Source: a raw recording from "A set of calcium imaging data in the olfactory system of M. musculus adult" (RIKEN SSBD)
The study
The collection holds in vivo two-photon GCaMP recordings from sensory neuron cell bodies, their axon terminals in glomeruli, and mitral/tufted cells of adult mice, comparing activity during nasal airflow and during odors at several dilutions.

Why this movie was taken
It is one full-field odor trial of many, not selected for its content. The mouse is living and tracheotomized, with artificial sniffing (one cycle per 0.6 s, inferred). GCaMP3 is taken to be in mitral/tufted cell dendrites in glomeruli (inferred). The odor is methyl benzoate 1:100 (from the file name); onset near 55 s is inferred from other trials, and offset is not given. Both panels show the same 509 x 509 µm field, 1.99 µm per pixel. Left: fluorescence in gray. Right: dF/F against the mean of 48-53 s; black no change, red to yellow to white increase, blue to cyan decrease. The 88 frames, 0.429 s apart, cover 39.9-77.3 s of an 81 s recording. A 3-frame running mean and 4 µm blur soften detail; there is no motion, bleaching or detector-offset correction. Single sniffs cannot be resolved, and fast flicker may be aliasing.

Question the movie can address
Does fluorescence change around the inferred odor time, and if so where, in which direction and for how long?

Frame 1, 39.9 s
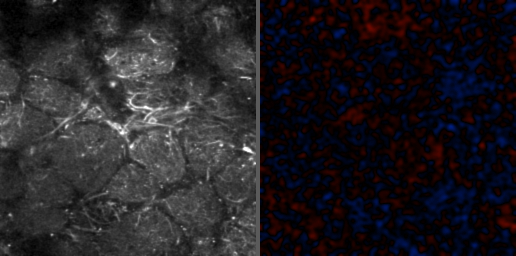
The dorsal olfactory bulb is seen here at its glomerular layer, where the smell signal first crosses a synapse. Rounded glomeruli roughly 70-140 µm across pack together, separated by dark seams that probably hold unlabelled periglomerular cell bodies, glia and capillaries. Within each one, the fine mottled signal fits mitral/tufted apical tufts filled with GCaMP3, and the bright strands running between glomeruli are probably their dendrites.

In mice generally, sensory neurons expressing one receptor type converge on the same few glomeruli and release glutamate onto these tufts; calcium enters as the tufts depolarize, so GCaMP3 brightens. Periglomerular and short-axon cells supply inhibition that can push a tuft below its resting activity. Airflow alone can also drive mechanosensitive sensory neurons, so artificial sniffing should keep the tufts partly active even without odor. Methyl benzoate will test which glomeruli gain or lose activity on top of that.

About 15 s before the inferred onset, the network is at its pre-odor baseline. Most of the field shows only fine-grained noise, but a few faint patches approaching glomerular size sit slightly above or below the 48-53 s reference, probably slow spontaneous or sniff-related drift, although small tissue movement could produce the same pattern. No glomerulus is strongly activated.

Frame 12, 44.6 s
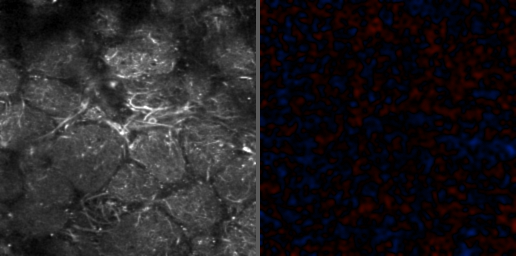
The mitral/tufted tufts are still at their pre-odor baseline, with fluctuations but no sustained response. The faint patches seen at 39.9 s faded, so they look more like passing fluctuations than a steady drift. Around 41.6 s one glomerulus-sized patch, roughly over the small glomerulus below the centre, rose weakly and was almost gone within a second. At about the same time a broader weak decrease crossed several glomeruli on one side of the field, then largely cleared by 44.6 s.

A brief rise confined to about one glomerulus would fit its tufts sharing input from one receptor type and being coupled to each other, as known from other work. A dip that ignores glomerular borders fits less well with local inhibition and may be slight tissue movement or aliased sniff activity. The small decrease that persists at the field edge lies on a very bright structure, where a tiny shift could mimic a calcium drop.

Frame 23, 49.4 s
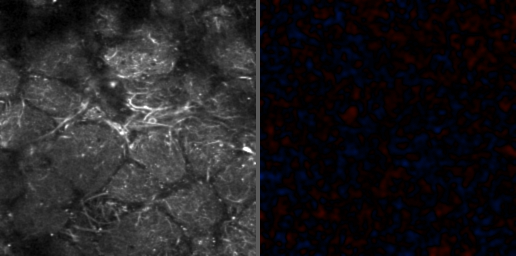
The mitral/tufted network is still in its pre-odor state, but its fluctuations now look partly organized by glomerulus. From about 46.3 s, calcium signal rose weakly in the tufts of the rounded glomerulus just right of centre, below the dendrite tangle. It was clearest at 47.6 s and had largely faded by 48.5 s. The neighbouring glomerulus toward the field edge dipped first, most strongly at 46.3-46.8 s, and then recovered.

A rise roughly filling one glomerulus fits its tufts depolarizing together, probably through spontaneous or airflow-driven input. The neighbour's dip could reflect short-axon or periglomerular inhibition, but it precedes the peak of the rise, and the bright structure at the edge dims with it and brightens afterward, so a slight tissue or focus shift remains plausible. The dip follows a glomerular outline better than the earlier broad one did, which makes a neural origin somewhat more plausible.

The quiet field at 49.4 s partly reflects its place inside the 48-53 s reference period.

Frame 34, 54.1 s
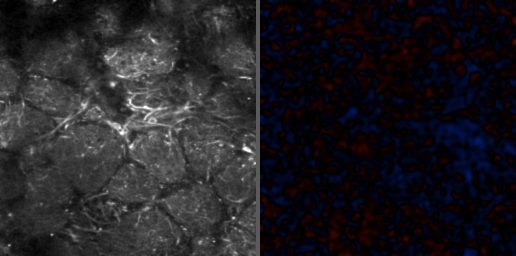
The mitral/tufted tufts still show only weak, brief fluctuations before the inferred odor onset, most clearly in the glomerulus toward the field edge that dipped at 46 s. Its calcium signal rose at 50.2 s across an area roughly its size, fell back to slightly below reference by 51.1 s, and is now in a broader decrease at 54.1 s. The rounded neighbour dimmed only faintly near 52.4 s.

Swings in both directions suggest tufts with ongoing resting activity that spontaneous or airflow-driven input can raise, and that weaker input or local inhibition can lower. The bright edge structure dimmed most at 53.2 s, when this glomerulus showed no coherent dip, so a simple sideways shift explains the 54.1 s decrease less well; a focus change remains possible.

This decrease precedes the inferred onset and resembles the earlier dip, so it is probably not an odor response, although the onset time is itself uncertain. Whether it deepens or reverses will be informative.

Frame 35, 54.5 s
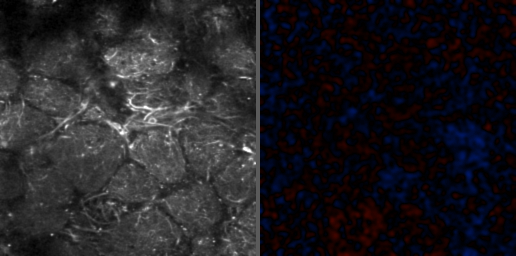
The mitral/tufted tufts show opposite weak changes in different places, but still no strong odor response. In the glomerulus toward the field edge, the calcium decrease persists without deepening and now follows that glomerulus somewhat more closely. A fainter decrease appears over the small glomerulus below centre, while the rounded glomerulus between them stays near reference. Around the looping dendrites beside the small glomerulus, a weak rise already hinted at in 54.1 s becomes more coherent.

Decreases separated by an unchanged glomerulus, with a rise nearby, are harder to explain by a uniform brightness change. They fit local differences in excitatory drive or periglomerular/short-axon inhibition, but uneven focus drift could also do this, and the rise does not clearly fill one glomerulus.

Because the 3-frame average makes neighbouring frames share data, this brief persistence is weak evidence. With onset only inferred near 55 s, these changes could be continuing baseline fluctuation or, less likely, the earliest odor effect.

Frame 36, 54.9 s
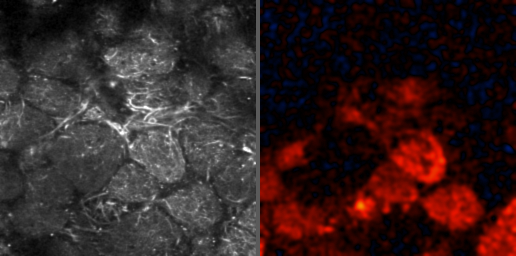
The odor has very probably reached the nose: mitral/tufted tufts in several glomeruli depolarize together. Within one frame, calcium signal rises in the rounded glomerulus right of centre, the small one below it, the next one toward the lower edge, the corner glomerulus and patches across the lower opposite side. The hottest spot lies among the looping dendrites. Tissue movement is unlikely, because the rises fill glomerular outlines, the fluorescence image brightens without shifting, and neighbours such as the large glomerulus left of centre and the bright upper one stay near reference.

This selectivity fits methyl benzoate exciting certain receptor types, whose axons release glutamate onto their own tufts. The rounded glomerulus rises most along one rim, perhaps because input or dendritic branches are uneven there.

The small glomerulus reversed its faint decrease, and the edge glomerulus returned near reference, so neither dip looks like early odor suppression. Averaging blurs onset by about a frame and dilutes the first rise, so firing order cannot be read.

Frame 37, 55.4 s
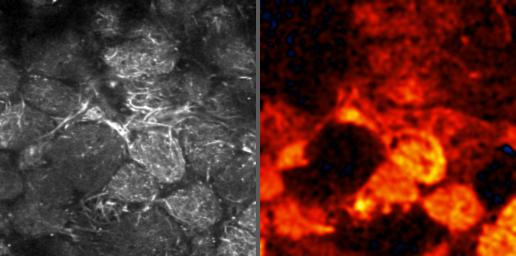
The odor-driven depolarization is strengthening and recruiting more tufts. Calcium signal climbs in the glomeruli that responded first, while the large glomerulus left of centre, the one below the looping dendrites and the one toward the opposite edge stay near reference. These sharp borders with active neighbours suggest the quiet tufts receive little methyl benzoate input, or have it cancelled by inhibition. With no clear drop below reference, suppression is not evident.

In the rounded glomerulus, the same bright rim and dim interior pockets persist as signal rises, so the unevenness is probably structural, with the pockets perhaps holding vessels or unlabelled processes. The strands converging above the silent large glomerulus also light up, possibly because spikes carry calcium entry along primary dendrites.

The bright upper glomerulus, near reference at 54.9 s, now joins a weaker, diffuse rise, which could be weaker odor input, lateral excitation or out-of-focus signal. Frame averaging contributes to the apparent ramp.

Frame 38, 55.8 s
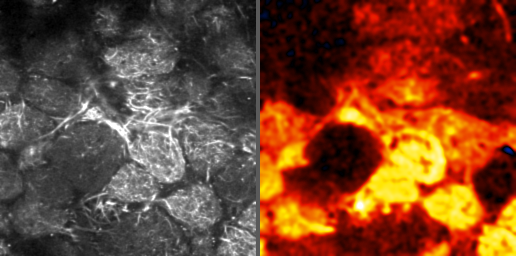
The odor response is climbing steeply, with every glomerulus that answered first gaining calcium and more tufts joining. The glomerulus beside the rounded one, only weakly raised at 55.4 s, now fills to its border at an intermediate level, while the silent glomerulus next to it stays near reference. Graded levels with sharp edges fit receptor types receiving different methyl benzoate drive, and argue against global brightening. Slow GCaMP3 kinetics, sniff-by-sniff build-up and frame averaging could each stretch the climb.

The large glomerulus left of centre still barely changes. The one below the looping dendrites has warmed weakly, perhaps from weak input or scattered light from active neighbours.

Small round knobs, some on short stalks, hang from the lower border of the small glomerulus and brighten with it. At roughly 15 µm, they are probably external tufted cell bodies that send dendrites into this glomerulus, although dendrites crossing the focal plane could look similar.

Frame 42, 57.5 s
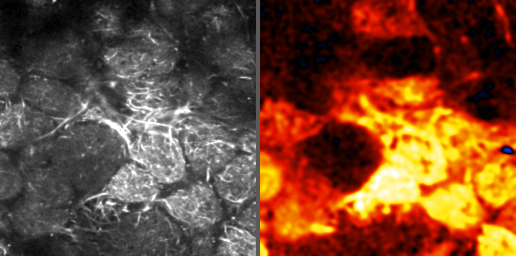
The odor response is moving from a shared rise to different time courses in different glomeruli. Tufts in the rounded glomerulus reach about their highest signal at 56.2 s, then ease slightly, while the small glomerulus below it keeps climbing to 56.7 s and stays strongest.

A second glomerulus at the field edge, below the one that dipped before the odor and still silent at 55.8 s, lights up from about 56.2-56.7 s and is strongly active by 57.5 s. My earlier suggestion that quiet tufts lack input therefore fails for this one. The rise fills its outline without a shift, so a neural delay of over a second is likely: its receptor may need more accumulated odor, its glutamate input may build slowly over successive sniffs, or early inhibition may have relaxed.

Other tufts answer only briefly. The bright upper glomerulus peaks at 56.2 s and falls back to about reference, and the strands above the large silent glomerulus lose half their rise. A small compartment on its far side, raised nearly 80% at 55.8 s, has already dropped to about 20%. Receptor adaptation or growing periglomerular/short-axon inhibition could cut these responses short. Faint below-reference patches high along the same field edge may be weak suppression, but are close to noise. The large glomerulus itself still barely responds.

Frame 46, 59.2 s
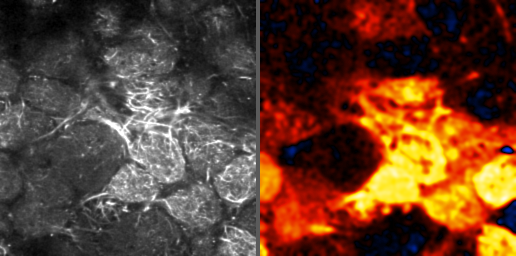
The odor response is narrowing to fewer glomeruli, and likely suppression is emerging around them. Tufts in the late-responding glomerulus toward the field edge keep gaining calcium to 58.8 s and now rival the small glomerulus, whose signal eases after 58.0 s. The next one toward the lower edge also dims, while the rounded glomerulus stays high with the same bright rim. One rising as others fall argues against odor simply fading everywhere.

The glomerulus below the looping dendrites has lost its weak rise and shows patches just below reference. Two small areas reverse outright: the compartment beside the large silent glomerulus, strongly excited at 56 s, is now about 9% below reference, and a patch between the late responder and the corner glomerulus also swings from strongly raised to below. The dips high along that field edge persist faintly, while the bright upper glomerulus merely sits at reference. Tufts passing from excitation into suppression fit inhibition by short-axon and periglomerular cells, but also a fall in sensory drive below its resting level; in other recordings, suppressed tufts usually receive less glutamate too [PMC8059884]. The large silent glomerulus stays slightly above reference, so a uniform focus change is unlikely.

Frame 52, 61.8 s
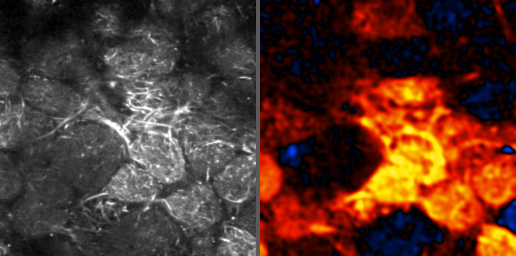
The odor response is easing, and tufts in the late-responding glomerulus toward the field edge, among the strongest until about 59.7 s, now lose calcium fastest, falling by half to an intermediate level by 61.8 s. The rounded and small glomeruli dim more slowly, so the last to start is falling ahead of the first. If its receptor is less sensitive to methyl benzoate, falling odor would silence it early; growing inhibition or receptor adaptation could also do this. With odor offset unknown, these cannot be separated.

The glomerulus below the looping dendrites falls slightly further below reference until about 60.5-61 s, then holds there across most of its outline. Its sustained drop beside still-active neighbours fits lateral inhibition, but reduced sensory or airflow drive would look the same.

The small compartment beside the large silent glomerulus sinks further, to about 20% below reference, most strongly at a compact spot that was bright before the odor and lit up with it. These are labelled processes that were excited a few seconds ago, so a switch from excitation to suppression is more likely than a vessel displacing tissue. The large glomerulus itself stays slightly above reference, so the dimming is local.

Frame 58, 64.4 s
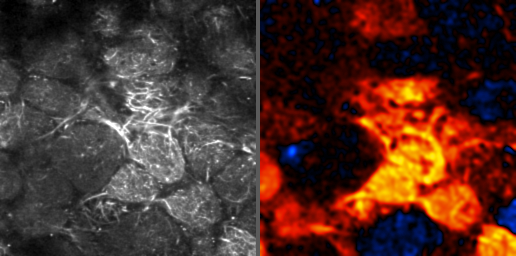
The tufts of the late-responding glomerulus have now shut off almost completely while their neighbours keep responding. Their calcium signal drops from about 45% above reference at 61.8 s to about 12% by 64.4 s, with no clear undershoot. The glomerulus between this one and the rounded one fades a little too, while the rounded, small and lower-edge glomeruli ease only slightly.

Since the late responder rivalled the small glomerulus at its peak and cleared within a few seconds, slow GCaMP3 decay alone probably cannot explain the lasting signal elsewhere. Those tufts are probably still being driven, by remaining odor at more sensitive receptors or by excitation sustained within the glomerulus. Falling odor, adaptation and inhibition all remain possible for the shutoff.

The glomerulus below the looping dendrites sinks slowly, to about 5% below reference. Its drop deepens as the late response ends, so inhibition driven mainly by that glomerulus is unlikely. Circuits recruited by the still-active ones could hold it down, or its own sensory drive may have fallen. The compartment beside the large silent glomerulus also stays suppressed.

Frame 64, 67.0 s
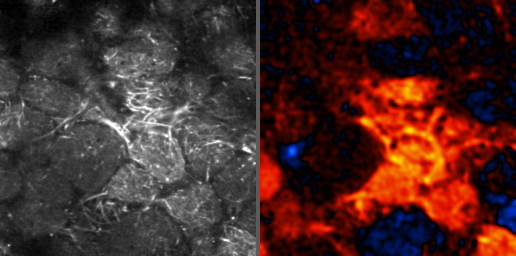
The odor response held a plateau and is now starting to fall in several glomeruli at once. Tufts in the small and lower-edge glomeruli keep nearly steady calcium until about 65.7 s, ease, then drop more clearly between 66.6 and 67.0 s. The corner glomerulus dims too. The small glomerulus, earlier the stronger, now lies below the rounded one, whose bright rim persists.

A near-simultaneous fall across glomeruli fits a shared cause, probably odor leaving the nose, although adaptation or growing inhibition could contribute. The rounded glomerulus may outlast the others because its receptor is more sensitive or its tufts sustain excitation. The knobs below the small glomerulus dim as well, but so does most of the active tissue, so this says little about which glomerulus they belong to.

The glomerulus below the looping dendrites stays suppressed, so it shows no sign of recovery yet. The late responder has settled near reference with faint patches below it, too weak to call an undershoot.

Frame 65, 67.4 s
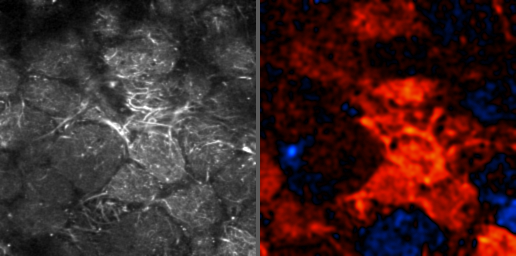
The mitral/tufted tufts are now losing their odor response together. Within one frame, calcium signal drops across the rounded, small and lower-edge glomeruli, the corner glomerulus and a patch at the opposite field edge. The rounded glomerulus, which I suggested might outlast the others, falls along with them and simply stays somewhat higher. Dimming everywhere cannot explain this, because the bright upper glomerulus instead rises from a slight dip to about reference.

This shared timing strengthens the case that odor is leaving the nose, removing receptor drive from all these glomeruli at once; adaptation alone would more likely stagger them. Frame averaging and GCaMP3 decay probably make the real fall look slower than it is.

The lower-edge glomerulus's interior dims more evenly than the strands along its border, perhaps because thick dendrites clear calcium more slowly or are less diluted by unresponsive tissue. The glomerulus below the looping dendrites stays suppressed, so its inhibition, if that is the cause, has not lifted yet.

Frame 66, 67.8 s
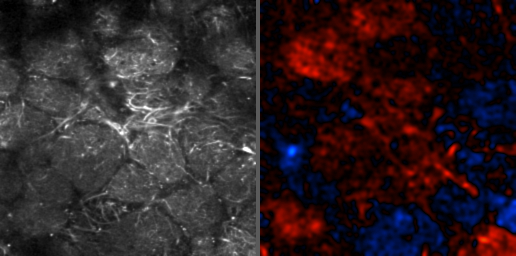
The odor response has collapsed: within one frame, tufts in the rounded and small glomeruli lose nearly all their raised calcium, and the lower-edge glomerulus falls below reference. Such an abrupt, shared fall fits odor leaving the nose, and it weakens my earlier idea that excitation within the glomerulus sustains the response. The undershoot probably reflects inhibition outlasting the odor drive, or hyperpolarization after firing.

Meanwhile the dimmer glomerulus beside the bright upper one gains calcium across its outline, having been only faintly raised at 67.4 s. An increase as its neighbours shut off is probably an odor-off response, perhaps rebound or release from lateral inhibition; it recurs at the collapse in two other trials of this odor, so chance spontaneous activity is unlikely. The suppressed glomerulus below the looping dendrites does not recover, however, so inhibition is not lifting everywhere.

A thin, beaded process crossing the seam beside the lower-edge glomerulus now stands out as the tissue around it dims. It may be a dendrite whose calcium clears slowly or that belongs to a cell still active, but a small local focus change could also bring it into view.

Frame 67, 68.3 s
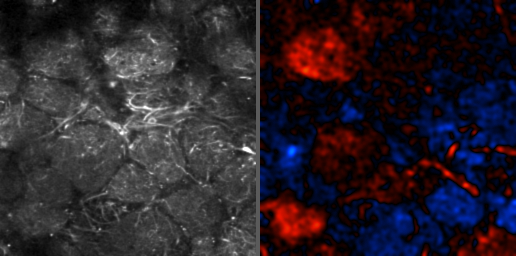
After odor drive collapses, the network is separating into undershooting and off-responding glomeruli. Tufts in the rounded glomerulus lose their last raised calcium and return to reference, with their rim slightly below; the lower-edge glomerulus falls to about 11% below, and the corner one dims. The small glomerulus keeps a faint residue. Inhibition outlasting excitation or after-hyperpolarization fits, and the large silent glomerulus stays slightly raised, so uniform focus drift does not explain the decreases.

The dimmer glomerulus beside the bright upper one stays raised and now stands out to its border as surrounding signal fades. The glomerulus near the opposite lower edge, which had been easing with the others, turns upward again. Gains in separate glomeruli during a general fall support off-responses, probably from rebound or lifted inhibition, but the still-suppressed glomerulus below the looping dendrites shows no such release.

The thin process crossing the seam stays bright, and a short one nearby brightens, although tufts on both sides are now below reference and other fine processes beside them dim. Different cells' dendrites may be ending the odor in opposite states; sideways movement is too small to produce this, but a local focus change remains possible.

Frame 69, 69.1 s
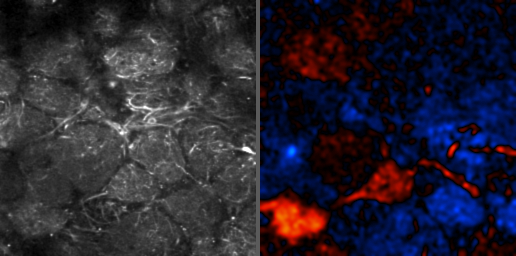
The mitral/tufted network is now producing staggered activity after the odor response, with different glomeruli rising and falling in turn. Tufts in the small glomerulus, down to a faint residue at 68.3 s, regain calcium through 68.7 s and fill their outline by 69.1 s, so that residue was a trough rather than the tail of a decay. The glomerulus near the opposite lower edge also strengthens and is now the most active, while the dimmer one beside the bright upper glomerulus fades after 68.7 s.

A second rise in an odor-excited glomerulus fits rebound or release from inhibition. The same restart follows the collapse by about the same delay in two other trials of this odor, so a chance burst of spontaneous activity is unlikely, although returning airflow-driven input could contribute. The rounded glomerulus stays slightly below reference, so the restart is local, and these opposite changes argue against a uniform focus drift.

A tapering extension lights up with the small glomerulus along a strand leaving toward the looping dendrites, probably dendrites of its own tufted cells. The round knobs under its lower border stay below reference instead of joining in, so they are less likely to be cell bodies driven by this glomerulus. The glomerulus below those loops remains suppressed.

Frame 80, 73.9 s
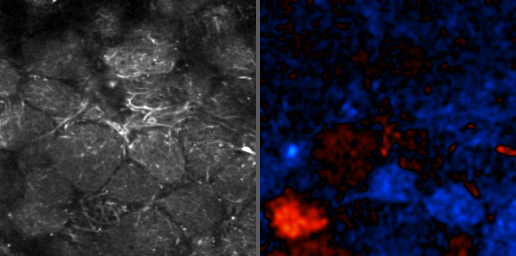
The network's staggered after-activity is dying down, and the small glomerulus's restart proves brief. Its tufts stay active through 70.0 s, ease at 70.9 s, lose most of their raised calcium by 71.7 s and sit clearly below reference by 73.0 s. This looks like a late version of the lower-edge glomerulus's undershoot, probably from inhibition or after-hyperpolarization following the second burst. Because the same rise and fall follow odor in two other trials, they are more likely stimulus-driven than spontaneous, though withdrawn airflow drive could also lower the tufts. Its tapering extension falls with it and even faintly undershoots, supporting shared tufted-cell dendrites.

The rounded glomerulus meanwhile recovers to about reference and slightly above in patches, so these undershoots run on separate clocks. The glomerulus near the opposite lower edge only eases after about 70 s, the longest-lasting off-response. The suppressed glomerulus below the looping dendrites looks fainter and patchier by 73.9 s, perhaps beginning to recover, while the compartment beside the large silent glomerulus shows no recovery.

The thin process in the seam and the short one nearby fade together by 73.9 s, while sideways tissue position hardly changes. Ending activity in those dendrites or a local focus change fits better than sideways movement.

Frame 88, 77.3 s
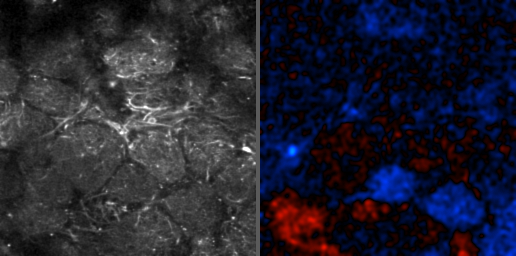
The network is settling unevenly, and the odor's after-effects outlast the movie. Tufts in the small and lower-edge glomeruli stay about 15% below reference across their outlines, with little recovery since 73.9 s. The small compartment beside the large silent glomerulus, excited only at odor onset, remains the most deeply lowered. Several seconds is long for after-hyperpolarization alone, so continuing inhibition or reduced sensory drive seems more likely. Bleaching would not pick out these outlines while other glomeruli sit at or above reference. The small glomerulus's tapering extension stays lowered too, in keeping with shared dendrites.

The off-responding glomerulus near the opposite lower edge slowly loses calcium but remains the most active, while a strip below it brightens slightly from 76.0 s. The glomerulus below the looping dendrites returns to about reference, so its long suppression has largely lifted. The loops themselves rise weakly from 75.2 s, and so do the round knobs nearby at the end, although the small glomerulus they hang from stays low; renewed activity in other tufted cells could explain both.

The large glomerulus that barely responded to odor holds a faint rise until about 76.0 s, then becomes patchy. The bright edge structure fades afterward, so slight tissue movement still limits the reading of these weak changes.

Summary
Sensory axons carrying one receptor type drive mitral/tufted tufts within a glomerulus, while periglomerular and short-axon cells can inhibit them. GCaMP3 reports the resulting calcium, not inhibition itself. Until 54.5 s the tufts showed only weak, brief fluctuations. At 54.9 s several glomeruli brightened together, then climbed to different levels: the rounded glomerulus peaked near 56.2 s and the small one near 56.7 s, and both eased to about half by 66 s. The late-responding glomerulus at the field edge began only at 56.2-56.7 s, rivalled the strongest by 58.8-59.2 s and was nearly off by 64.4 s. The bright upper glomerulus answered for about 2 s. The large glomerulus left of centre barely responded, but a small compartment beside it was strongly excited at onset, then dropped below reference by 59 s and stayed there. The glomerulus below the looping dendrites rose weakly, then stayed below reference from 59.2 s until about 77 s. The remaining responses fell together between 67.0 and 67.8 s, probably as odor left. Afterward some glomeruli undershot, others rose, and the small one restarted briefly at 68.7-70.0 s before dropping. Lasting increases and decreases remained at 77.3 s.

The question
Yes: fluorescence changes clearly around the inferred odor time. Increases begin at 54.9 s, fill many but not all glomeruli, and mostly last about 12 s, with one late response lasting roughly 7 s and a few lasting only 2-3 s. The 54.9 and 59.2 s frames show the borders, and 67.8 s shows the collapse. Decreases are fewer and smaller: during odor in the compartment beside the large glomerulus (over 20%) and below the looping dendrites (about 5%), and after it in the small and lower-edge glomeruli (about 15%). Two other trials of the same odor in the same field repeat the onset within about one frame, the late response, the suppression, the collapse and the after-responses. These events are therefore tied to the stimulus, and not chance fluctuation or bleaching. Without an odor time stamp or an airflow-only control, the movie cannot prove that methyl benzoate rather than a change in airflow caused them, or measure latency precisely. Sideways tissue shift stays below 1 µm, but local focus changes limit the reading of fine processes and the weakest changes.

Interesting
1. The late-responding edge glomerulus starts more than a second after the others and shuts off before its neighbours (56.2-64.4 s). Its receptor may be less sensitive, its input may build and adapt over sniffs, or inhibition may gate it. I am confident of the timing, which repeats across trials, and unsure of the cause. Repeating dilutions while imaging its sensory axon terminals would separate input from local circuitry.

2. Two regions stay suppressed after being excited at onset: the compartment beside the large glomerulus to the end, and the glomerulus below the looping dendrites for about 10 s after its neighbours shut off. Lasting inhibition or lost sensory drive could explain this; in other work, suppressed tufts usually receive less glutamate as well [PMC8059884]. I am fairly confident it is neural, because it repeats and the adjoining large glomerulus does not dim. Test by imaging glutamate and calcium together, with airflow-only trials and GABA-receptor block or short-axon cell silencing.

3. After odor, the dimmer upper glomerulus rises at the collapse, the small glomerulus restarts and then undershoots, and the one near the opposite lower edge, already raised during odor, strengthens again. Rebound or released inhibition is possible. The rises and their timing after the collapse are secure across three trials; the mechanism is not. Varied odor durations would show whether they follow offset, and faster imaging locked to sniffs would show whether airflow drives them.

